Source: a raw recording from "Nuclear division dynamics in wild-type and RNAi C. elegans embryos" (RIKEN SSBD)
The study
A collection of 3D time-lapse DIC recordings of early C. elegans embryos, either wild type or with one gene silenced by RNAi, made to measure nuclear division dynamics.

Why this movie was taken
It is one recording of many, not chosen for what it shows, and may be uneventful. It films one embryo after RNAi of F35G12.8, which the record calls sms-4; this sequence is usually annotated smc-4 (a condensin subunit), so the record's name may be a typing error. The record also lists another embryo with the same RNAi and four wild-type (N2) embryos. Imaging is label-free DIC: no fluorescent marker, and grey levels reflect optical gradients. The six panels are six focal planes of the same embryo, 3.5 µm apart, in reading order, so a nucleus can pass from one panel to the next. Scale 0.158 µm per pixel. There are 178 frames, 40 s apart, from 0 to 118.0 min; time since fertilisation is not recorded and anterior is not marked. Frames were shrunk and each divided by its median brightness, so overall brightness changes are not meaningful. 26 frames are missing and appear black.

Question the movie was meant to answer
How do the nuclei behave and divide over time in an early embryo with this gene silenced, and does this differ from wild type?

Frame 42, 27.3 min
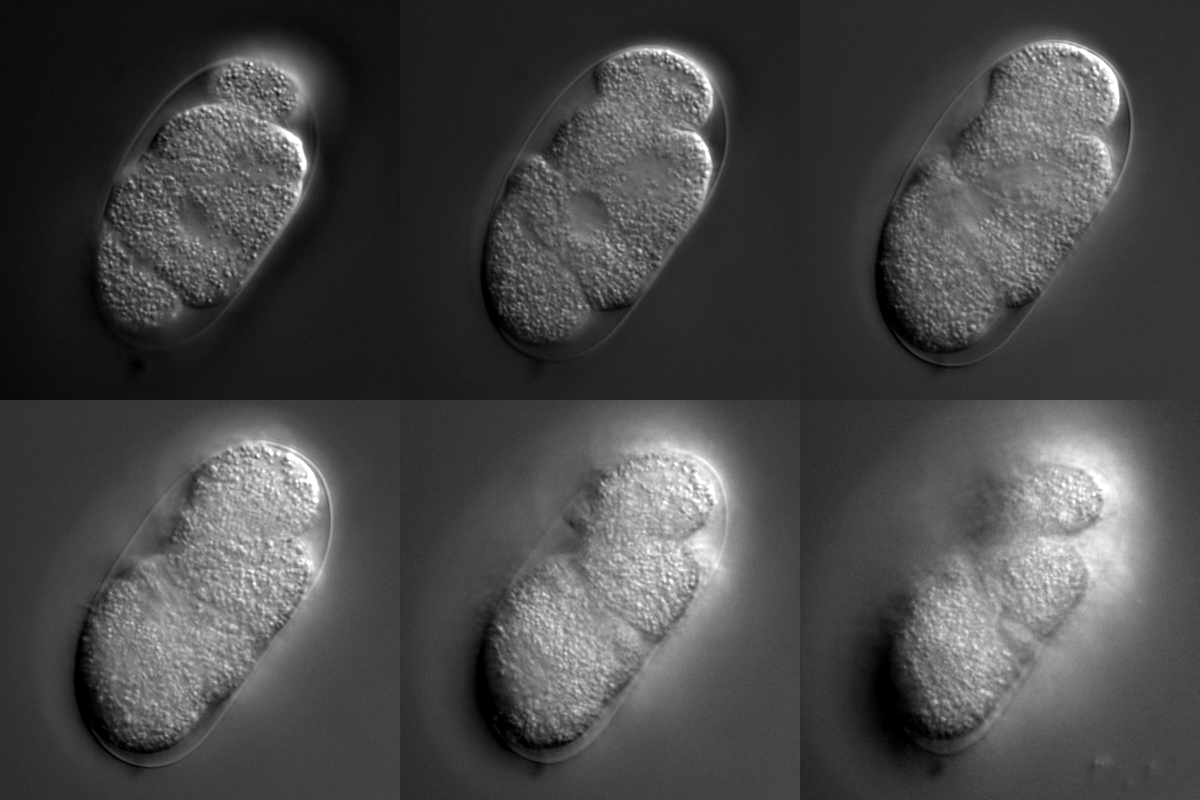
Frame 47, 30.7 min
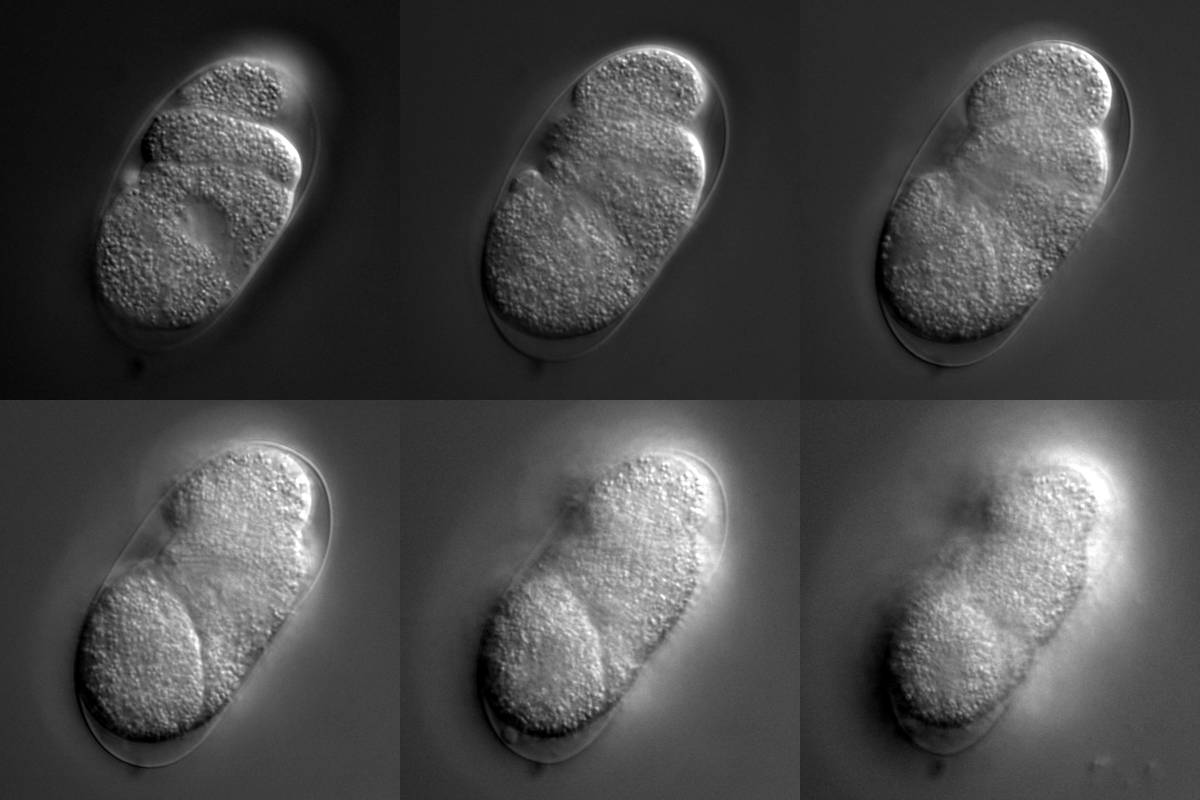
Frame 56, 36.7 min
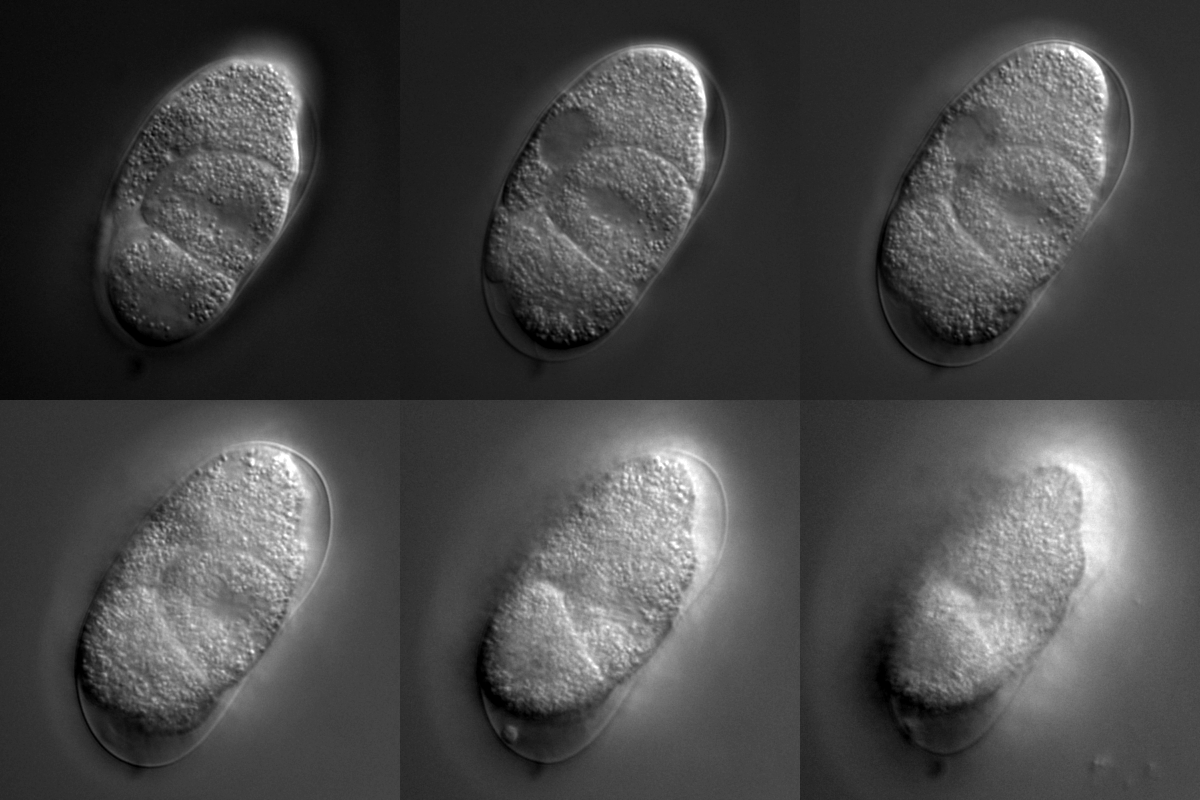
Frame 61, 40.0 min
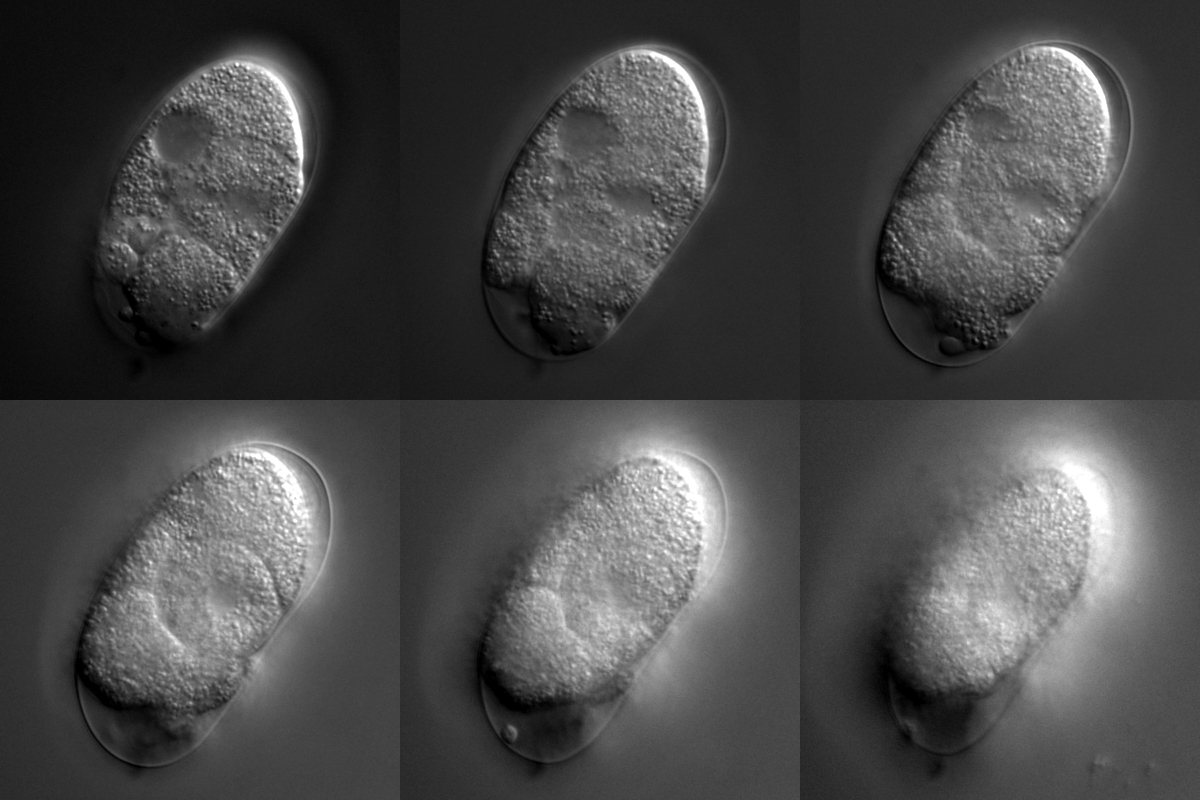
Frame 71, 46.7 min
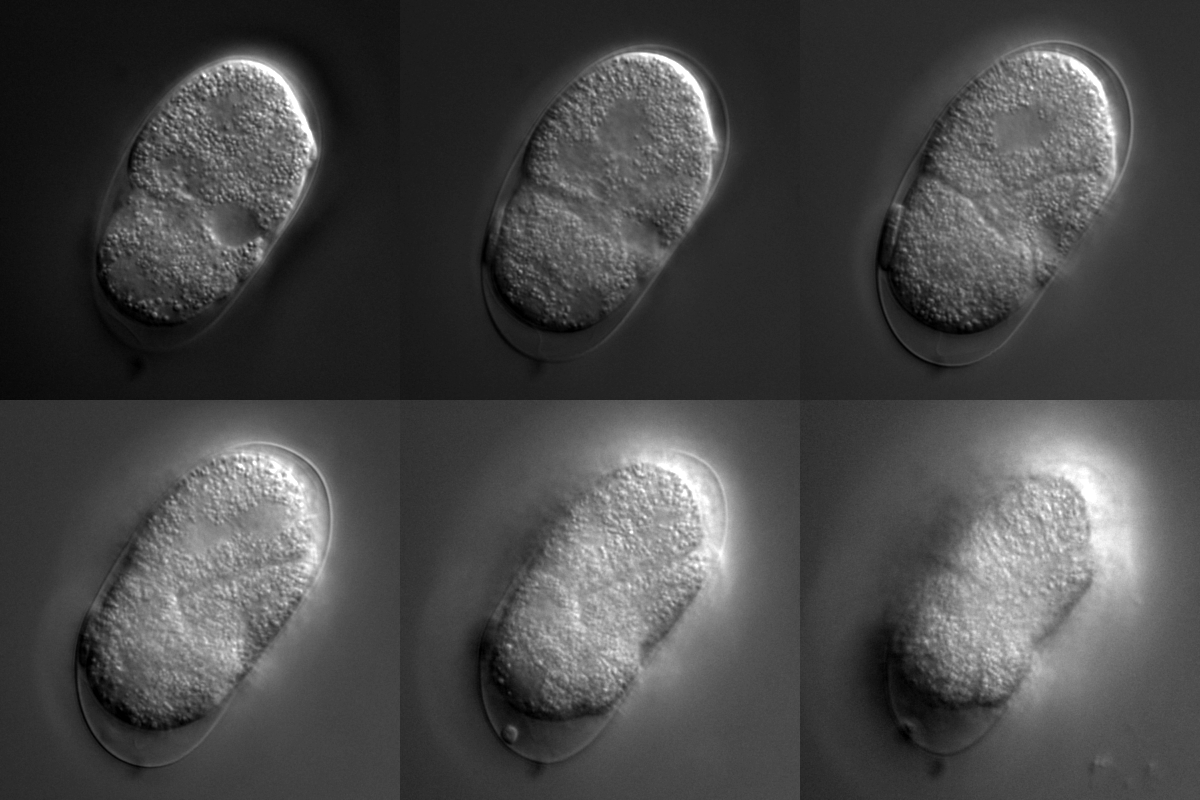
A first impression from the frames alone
Chromatin may pass almost entirely to one AB daughter, leaving the other cycling without a resolved nucleus. Seen: by 26.7 min ABp rebuilds a compact nucleus against its contact with ABa, while ABa shows only streaky, granule-poor areas. No outlined nucleus is resolved in ABa through about 56 min, yet it furrows at 38-43 min and again at 54-56 min. Known: condensin loss causes massive anaphase bridging. Inference: besides stretching or tearing symmetrically, a bridged chromatin mass may be captured by one daughter, while the other inherits a centrosome with little DNA. The two later granular anterior lobes would then be its descendants. ABa held a diffuse clear area at 36.7 min, and faint deep ovals appeared near the anterior lobes at 60-68 min, so a small or blurred nucleus is not excluded.

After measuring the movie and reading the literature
One AB daughter cycles without a visible nucleus
In two of two worm embryos treated with RNAi against a sequence usually annotated as a chromosome-compaction gene, the front daughter of the AB cell showed no recognisable nucleus in the imaged planes, yet it seemed to separate two spindle centres and began to furrow, while its sister had a nucleus.

No marker for DNA or spindles exists in these movies, so the first reader's claim about where the chromatin went cannot be tested here. What can be tested is whether a nucleus is visible, and that part holds up.

After AB divides, ABp rebuilds a compact nucleus at its contact with ABa, and ABa shows none in any of six planes. I scored the smoothest patch in each cell against the rest of the cell. Wild-type ABa contains a nucleus-like patch in 26 of 26 frames from four embryos. In the main movie ABp does in 11 of 11 frames and ABa in 0 of 7. In the second RNAi embryo ABp does in 6 of 10 and ABa in 0 of the same 10. That embryo is the weaker case, because its upper part lies outside the stack.

ABa is not inert. From about 32 min it holds two clear zones, at the top and bottom of the cell, with granular cytoplasm between. It deforms at about 37 min and forms two lobes by about 41 min; ABp notches some minutes later, and the second embryo shows the same order. I read the zones as spindle poles, which is inference. Published embryos without chromosomes still duplicate their centrosomes, so a cycling cell without a nucleus is plausible, although cytokinesis was impaired in those embryos.

Several results count against a strong reading. The late clear zones in ABa pass the smoothness score in 3 of 6 frames and the two-plane test in 2 of 6. The two-plane test also misses most frames of the visible ABp nuclei. ABp's smooth area is not larger than in wild type, so it gives no sign of a double share of DNA. The nucleus at upper left at 36-41 min belongs to the fused P1 cell, not to ABa. I could not establish whether ABa's furrow completes.

Could processing create this? Each plane is a single raw focal plane, shrunk and brightness-scaled, with no projection or averaging. The same processing leaves sister and wild-type nuclei visible. Missing frames were skipped. The 3.5 µm spacing and unimaged caps could hide a small or displaced nucleus.

The nearest opened paper reports massive anaphase bridging after smc-4 inactivation and describes the cut phenotype. What is left as new is a one-sided outcome at the AB division in two of two embryos. I found no report of it, but Bembenek 2013 could not be opened and the search covers only open papers. Histone, tubulin and membrane markers in ten or more embryos would decide it.

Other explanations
1. Small, torn or scattered chromatin in ABa that forms no DIC-visible nucleus: about 30%. For: bridges can be cut. Against: no micronucleus-like body recognised, but DIC cannot exclude it.
2. A nucleus outside the imaged depth: about 10%, higher for the second embryo. For: in the main movie z1 and z6 still cut 1064 and 1012 of 1443 µm²; in the second, z1 is almost the widest plane (1345 of 1428 µm²). Against: in the main movie the two clear zones flank fully imaged planes z3-4, where a nucleus would be expected.
3. Late or faint nuclear reformation around a normal DNA share: about 12%. For: the nucleus of the fused P1 cell is clear only at about 36 min and EMS of the second embryo at about 41 min; ABa of the main movie passes the score at frames 51 and 53. Against: those dips have no outline and sit at the cell's two ends.
4. Display or focus artefact: under 3%; sister and wild-type nuclei are found by the same measure.

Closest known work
Nearest opened: PMC4521082 (passages read). smc-4 inactivation in C. elegans embryos gives massive anaphase bridging; it describes a cut phenotype when bridged chromatin is separated at cytokinesis. Left as new: a one-sided outcome at the AB division, with ABa showing no nucleus.
PMC10627822 (passages read): C. elegans embryos without chromosomes still duplicate centrosomes periodically. Differs: whole embryo enucleated and cytokinesis impaired for several cycles; here one cell furrows beside a nucleated sister.
PMC5820297 (passages read): LEM-3 resolves bridges at the midbody; bridges after capg-1 RNAi are eventually resolved. It cites Bembenek 2013 (condensin, midzone, cytokinesis failure from bridges), not opened, the likeliest precedent for the P1 furrow regression.
PMC8160109 (one passage read): review mentioning binucleate cells after failed cytokinesis. No match.

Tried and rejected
Minimum texture score alone as a nucleus test: rejected for late frames, since clear zones reach 0.16-0.3.
Two-adjacent-plane test: works in wild type (25 of 26) but misses visible ABp nuclei near the top of the stack (4 of 11, 3 of 10) and passes ABa in 2 of 6 late frames, so it is not decisive.
Round nucleus at 36-41 min as ABa's: rejected, it is in the fused P1 cell.
ABp nuclear size as proof of extra DNA: came out against.
Close look at whether ABa's furrow completes: failed, no more pictures could be shown.
Plane area in wild type 071220 at z1 (1978 µm²) is a segmentation error and was not used.

